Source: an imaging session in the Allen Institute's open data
# Each picture sets its own level of inhibitory activity in mouse visual cortex

A picture flashed for a quarter of a second might be expected to give visual cortex a brief kick and then leave it as it was. In the inhibitory neurons of this mouse, the kick was only part of the response. Each of eight photographs, flashed repeatedly, held the inhibitory population around a characteristic level. That level lasted through the grey gaps between flashes and for as long as the picture kept returning. In the cells' calcium signal, the highest and lowest levels differed by about four times the response to one flash.

The cells largely agreed about the pictures. Two thirds of them were quieter under three of the pictures than under three others, while one cell in ten did the reverse. When the flashes ended, the majority climbed to one of its highest levels of the hour, although it had been low before they began. Some pictures may hold interneurons down, or may simply excite them less.

## The circuit and the experiment

Cortical inhibition comes from several families of cells. Parvalbumin (PV) cells closely follow local excitatory activity. Somatostatin (SST) cells inhibit excitatory cells and most other interneurons, but largely spare each other. VIP cells mainly inhibit SST cells (summarised by Dipoppa and colleagues, Neuron, 2018). A stimulus can therefore lower the activity of many interneurons by exciting a few. A fourth family, which includes neurogliaform cells, dominates layer 1.

In this four-month-old male mouse, the calcium indicator jGCaMP8s was targeted to all inhibitory families, without distinguishing them. Eight planes in primary visual cortex, from 40 to 305 µm deep, were each imaged 9.5 times a second for an hour. They span roughly layers 1 to 3. The account rests on 494 cell bodies, leaving out those at the edge of the field and a few possibly seen twice. Activity is given as ΔF/F, the fractional rise in fluorescence above a cell's baseline.

The mouse was in training on a change-detection task. One picture appeared for 250 ms every 750 ms, and a lick within 750 ms of a change earned water. The mouse caught 95 of 154 changes in time (62%), but also licked at 21% of comparable repeats. Early licks aborted 666 of 844 trials and postponed the next change. This impatience produced 160 long runs of a single picture, typically 17 s and up to 89 s, which gave slow responses time to develop. The mouse also hardly ran, exceeding 5 cm/s about 1% of the time, though it often nudged the wheel.

## A majority and a minority rank the pictures in opposite order

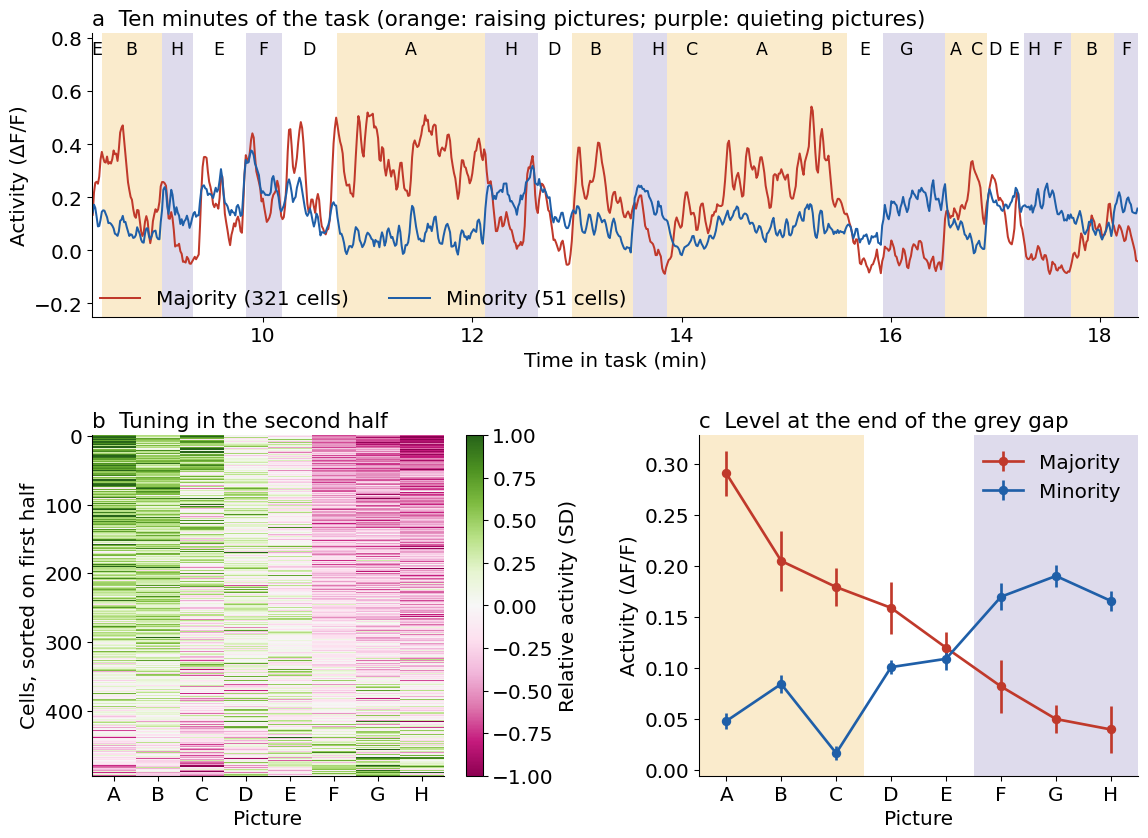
*Two groups of interneurons trade places as the pictures change (a). Cells keep their preferences across the hour (b), and the differences remain at the end of each grey gap (c, with standard errors across runs). Pictures are lettered along the population's main axis of preference.*

A repeated flash raised the average cell by 0.044. Yet at the end of the gap, 350 to 500 ms after the picture had gone, average activity ranged from 0.07 to 0.24 depending on which picture was being repeated. This standing level depended on the picture in 439 cells (89%). It also wandered widely, and the picture explained only 28% of the population's variation from run to run.

Preferences were far from evenly spread. Picture A was the best of the eight for 47% of cells, and picture H the worst for 38%. A single ordering accounted for 61% of all the picture tuning. I call the three pictures at one end "raising" and the three at the other "quieting", after their relative effect on most cells.

A majority of 321 cells (65%) averaged 0.25 during raising pictures and 0.07 during quieting ones. A minority of 51 cells (10%) did the reverse, at 0.08 and 0.22. The two groups are the ends of a continuum, and they were intermingled at every depth. Minority cells were more tightly tied to the flashes, with responses about twice as large.

The arrangement was stable, although the focus drifted by 6 to 14 µm. Of the cells assigned to a group in one half of the session, over 99% leaned the same way in the other half. More than 30 flashes into a run, the majority still stood at 0.32 for raising pictures and 0.10 for quieting ones. Wheel movement did not differ reliably between pictures, and allowing for movement and licking left the levels almost unchanged.

Nor did the majority simply borrow its signal from the surrounding mesh of axons and dendrites, since the cell body changed more than its surroundings in 99% of these cells. The minority's size is less secure, because subtracting that background can manufacture an opposite preference. With no subtraction, 38 of the 51 still leaned their own way, 27 of them clearly, against a background moving in the other direction.

These photographs were matched for overall brightness and contrast (Garrett and colleagues, eLife, 2020), but one patch of cortex sees only part of each. Other work shows that SST cells prefer strong stimuli, whereas high contrast suppresses VIP cells (Millman and colleagues, eLife, 2020). My guess is that the quieting pictures put strong structure in and around this patch's view, recruiting SST-like cells that suppress their neighbours. Neither the cell types nor the picture content could be checked here.

## Both groups rise faster than they fall

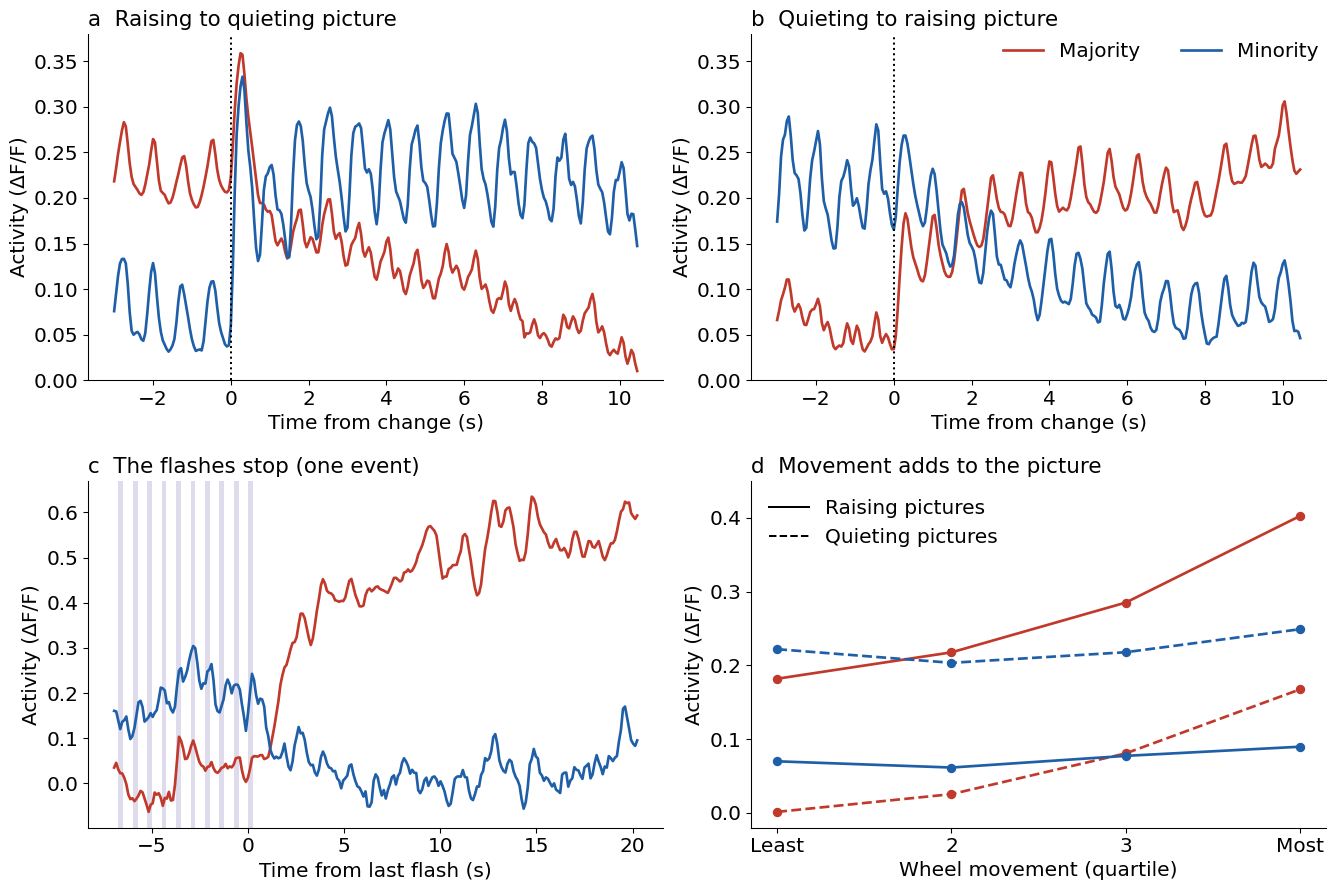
*Average activity of the majority (red) and minority (blue) around 26 changes towards a quieting picture (a) and 25 towards a raising one (b), at the end of the task (c), and at different amounts of wheel movement (d).*

When a quieting picture replaced a raising one, both groups jumped at the first flash. The minority reached its new level at once and stayed up, while the majority slid downward for about ten seconds, passing halfway at roughly 4 s. In the opposite direction the minority had no lead. The majority was halfway up in about 1.4 s and the minority halfway down in about 2.2 s, a difference within the noise.

Slow, opposing forms of adaptation are known among interneurons in this area (Heintz and colleagues, Nature Communications, 2022). However, calcium rises quickly and clears slowly, and every change adds a burst that hastens a rise and delays a fall. Estimates of the underlying firing made most of the switch within one or two flashes in both groups. The timing therefore does not show that one group drives the other.

Slow calcium also magnifies the standing level. In estimated firing, the spread between pictures at the end of the gap was only 1 to 1.5 times the flash response. Pictures with larger flash responses also tended to leave higher levels (correlation 0.74 across the eight). Leftover calcium is probably not the whole explanation: picture D evoked nearly twice the response of picture C (0.064 against 0.035), yet both left the same level, 0.15.

## The majority surges when the pictures stop

The task happened to end on picture H, the most quieting of all, and imaging continued for 20 s. The majority rose from 0.03 to 0.50, reaching halfway about 2 s after the last flash. Its new level exceeded that of nearly 99% of equally long stretches of the task. Of its cells, 96% rose. Meanwhile the minority fell from 0.21 to 0.02. The wheel moved only a third as much as during the task, so wheel movement does not explain the rise.

The more a cell had preferred raising to quieting pictures, the more it rose (correlation 0.67 across all cells), and the resulting pattern resembled that under picture A. This would fit a release from suppression. But the rise matched the cells' ordinary shared swings under an unchanging picture about as well (0.65).

This was a single event, and the 17 s measured before the task temper it. Then the minority was also low, but the majority sat at only 0.10, close to its level under quieting pictures. Absence of pictures is therefore not sufficient for high activity. The final surge may be a rebound, or arousal at the broken rhythm. VIP cells are known to ramp up when an expected flash is omitted (Garrett and colleagues, 2020), although the cells rising here were probably too numerous to be VIP cells alone.

Some structure did carry across conditions. Pairs of cells that fluctuated together in these two brief blank periods also fluctuated together from flash to flash during the task (correlation 0.45 across pairs). They were only slightly more alike in picture preference (0.15).

## Small movements lift the majority as much as pictures do

Even in a mouse that barely ran, 421 cells (85%) became more active with wheel movement, and only 23 became less so. From the stillest to the most restless quarter of the session, the majority rose from 0.18 to 0.40 under raising pictures, and from 0.00 to 0.17 under quieting ones. The two influences roughly added. A restless mouse viewing a quieting picture had about the same majority activity as a still mouse viewing a raising one.

The minority's average rose by only 0.02 to 0.03, with 30 of its cells rising and 11 falling. On held-out stretches, the picture sequence predicted 53% of the variation in its mean activity, and movement with licking predicted 5%. For the majority, each predicted 31%. The minority therefore reports mainly the picture, while the majority mixes the picture with the animal's state, probably through arousal-related input. Pupil size was not available to test that.

Two observations count against a simple seesaw of mutual inhibition. With the effect of the picture removed, the two groups fluctuated together (correlation +0.58, or +0.3 after heavy background subtraction), so their opposition appears between pictures and not from moment to moment. Also, running enhances SST responses to large stimuli in other work (Dipoppa and colleagues, 2018), whereas small movements did little to this minority. The quieting pictures might instead withdraw excitation from the majority, with the minority merely drawing on different inputs.

## Quieting pictures leave an echo

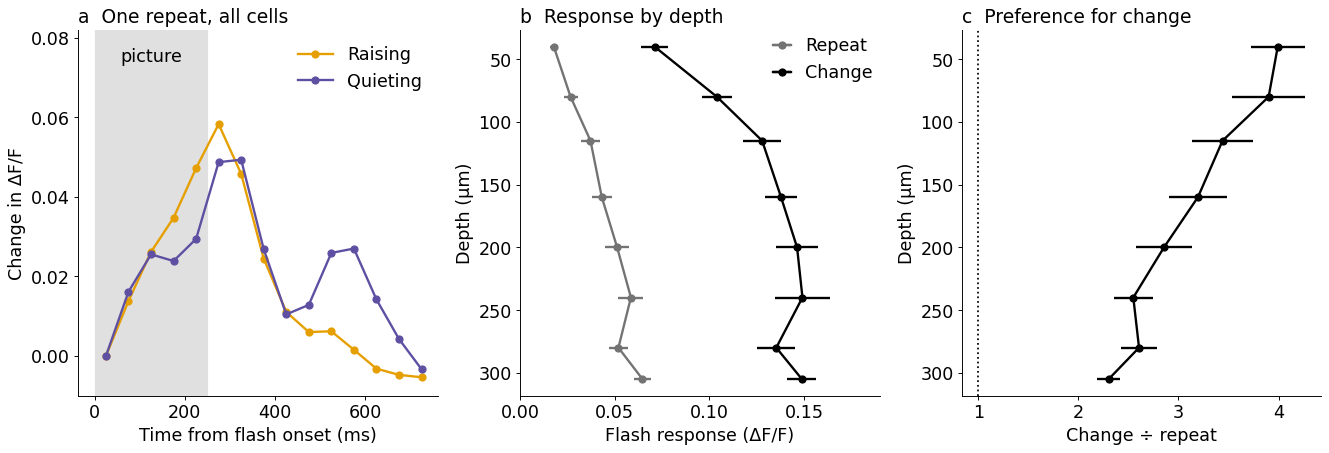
*The average repeat has an extra peak in the gap after quieting pictures (a). Responses to repeats grow with depth (b), while the relative preference for a change shrinks (c). Bars are standard errors across cells.*

The population began to respond about 50 ms after flash onset and peaked near 300 ms. After raising pictures it then decayed. After quieting pictures it dipped and rose again, peaking about 550 ms after onset, some 300 ms after the screen had turned grey. This echo appeared in 209 cells (42%) after quieting pictures, against 28 (6%) after raising ones. It was present in 49 of 62 quieting runs and in 9 of 59 raising runs.

The echo was stronger when the mouse neither licked nor moved, which argues against a motion artefact. It vanished when the standing level was high, even under quieting pictures, and was not visible after the change flash itself. It seems to belong to the quiet state of the network, although decaying calcium could hide it at other times.

It may be a delayed response to the picture's disappearance, or a rebound from inhibition. Together with an early shoulder near 125 ms, the peaks are spaced like a 4 to 5 Hz rhythm, and familiar stimuli are known to evoke 5 Hz oscillations in this area (Gao and colleagues, Journal of Neuroscience, 2021). These data cannot choose among those accounts. The echo does not look like anticipation, because it faded before the next flash. Only 15 cells (3%) were consistently rising just before flashes, and the population as a whole did so only under picture C. Such ramps are typical of VIP cells in well-trained mice viewing familiar pictures (Garrett and colleagues, 2020).

## Changes excite every depth, while repeats favour deeper cells

The first flash of a new picture evoked 0.128, about three times the response to a repeat. This enhancement was significant in 423 cells (86%), and only four showed the reverse. It was largely gone by the next flash.

Depth mattered a great deal. The response to repeats grew from 0.018 at 40 µm to 0.065 at 305 µm, while the response to changes only doubled, from 0.071 to 0.149. The ratio of change to repeat therefore fell almost steadily, from 4.0 in the top plane to 2.3 in the bottom one, although in absolute terms the top plane gained least from a change. The gradient was shallower without background subtraction (3.1 to 2.2), and nearly absent in the background itself (2.5 to 2.2), so it belongs mostly to the cell bodies.

A likely reason is the changing mixture of cell types. Deeper planes should hold more PV cells, which receive dependable sensory drive. Layer 1 cells may depend more on inputs that adapt strongly or that signal surprise. Since every change was also a chance of reward, this task does not separate those possibilities.

Almost no detected cell ignored the screen. Activity was locked to the flash cycle in 486 cells (98%), and in 467 even after deliberately heavy background subtraction. Only three cells showed no sensitivity to flashes, picture identity or changes, and their signals were unusually noisy.

## The cells signal a change well, except when the mouse ignores it

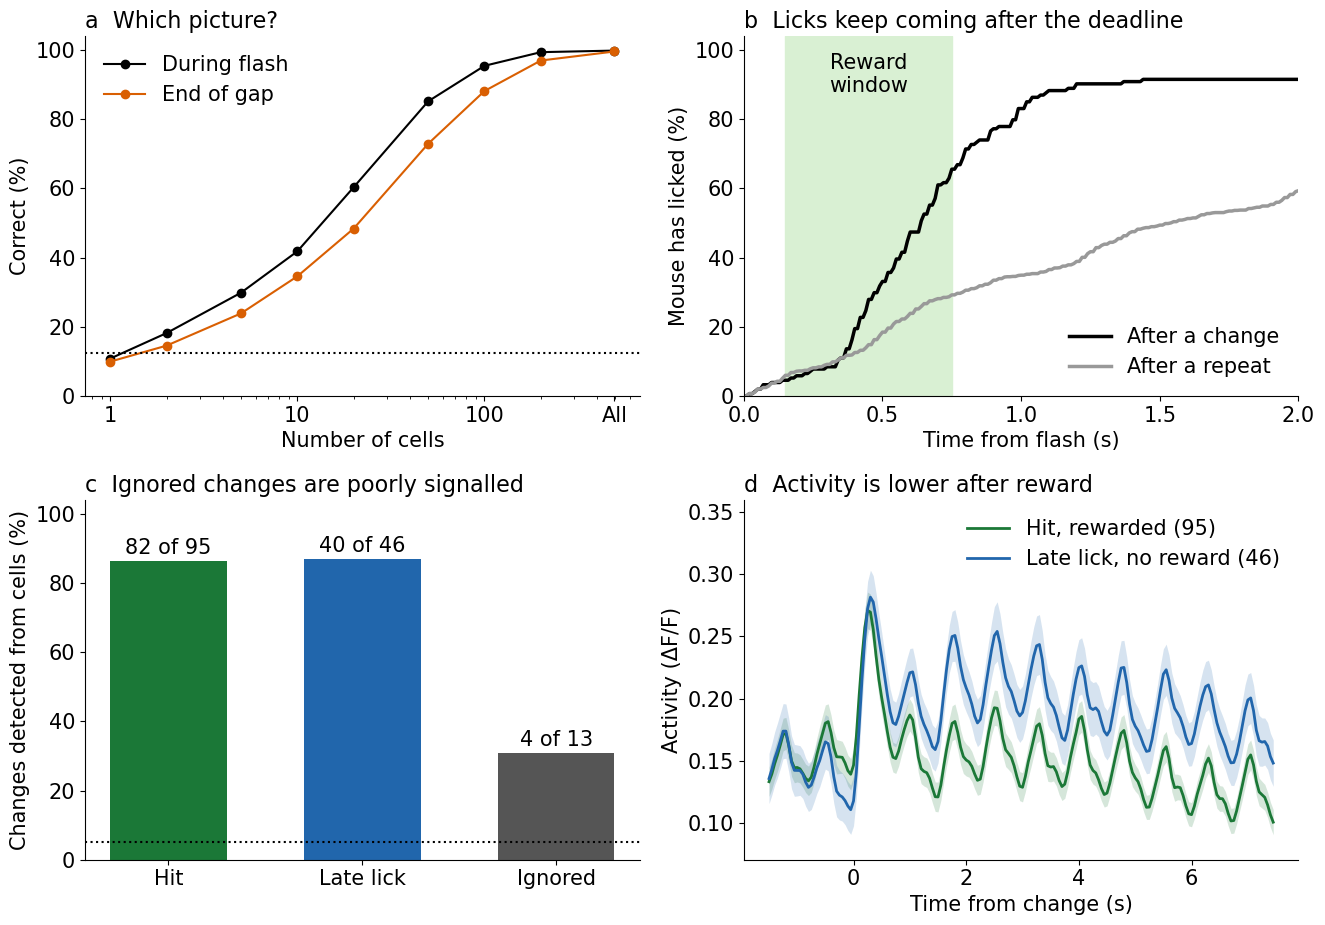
*Randomly chosen cells identify the picture (a). Most missed changes drew a late lick (b), and the cells signalled these as well as hits (c). Activity then diverged (d, with standard errors). Readouts were tested on held-out trials; dotted lines mark chance.*

Despite their shared preferences, the cells differed enough to identify all eight pictures. From one repeated flash, 10 random cells named the picture 44% of the time, 50 cells 85% and 100 cells 96%, where chance is 12.5%. The end of the grey gap was nearly as informative, giving 89% with 100 cells and over 99% with all of them. Downstream neurons would have that information only to the extent that it reflects continued firing.

Changes took few cells to detect. On a scale where 0.5 is chance and 1 is perfect, ten cells separated changes from repeats at about 0.8, and the whole population at 0.94. Behaviour could be read too. Ten cells distinguished moving from stiller moments at 0.77, and about 50 were needed to do as well for licking. Hits and misses were barely separable, at about 0.6, with early responses of 0.124 and 0.134.

But most misses were slow answers. On 46 of the 59 (78%), the mouse licked too late for water but within 1.5 s, against 29% for the same interval after repeats. A readout that falsely flagged 5% of repeats detected 86% of hits and 87% of these late-answered changes. It detected only 4 of the 13 changes that the mouse ignored. The average response to those was 0.087, smaller partly because of which pictures were involved. Slowness therefore probably arises beyond this circuit, whereas the few outright failures may reflect a weak visual signal.

The outcomes separated afterwards, in an unexpected direction. From 1.5 to 7.5 s after the change, activity was about 0.05 lower after rewarded hits than after misses, allowing for the picture and the preceding level. It was significantly lower in 202 cells and higher in only five. Wheel movement accounted for about a quarter of the difference. Reward activates most VIP cells early in the learning of an auditory task (Szadai and colleagues, eLife, 2022), but no widespread reward excitation appeared here. The drinking mouse may simply have settled, while an unrewarded lick left it restless.

## What this adds up to

In this one patch of cortex in one mouse, inhibitory cells carried two signals on different timescales. A brief, nearly universal pulse marked changes, whether the mouse answered promptly or late, and was weaker for the few it ignored. Beneath it lay a standing level, set about equally by the current picture and by the animal's movements, with a small group of cells running against the rest. The grey gap between flashes was therefore no neutral baseline: each new picture met inhibitory cells still marked by the previous one. If the quieting pictures work by suppression, the minority should prove rich in SST cells, and silencing it should make those pictures lose their effect.

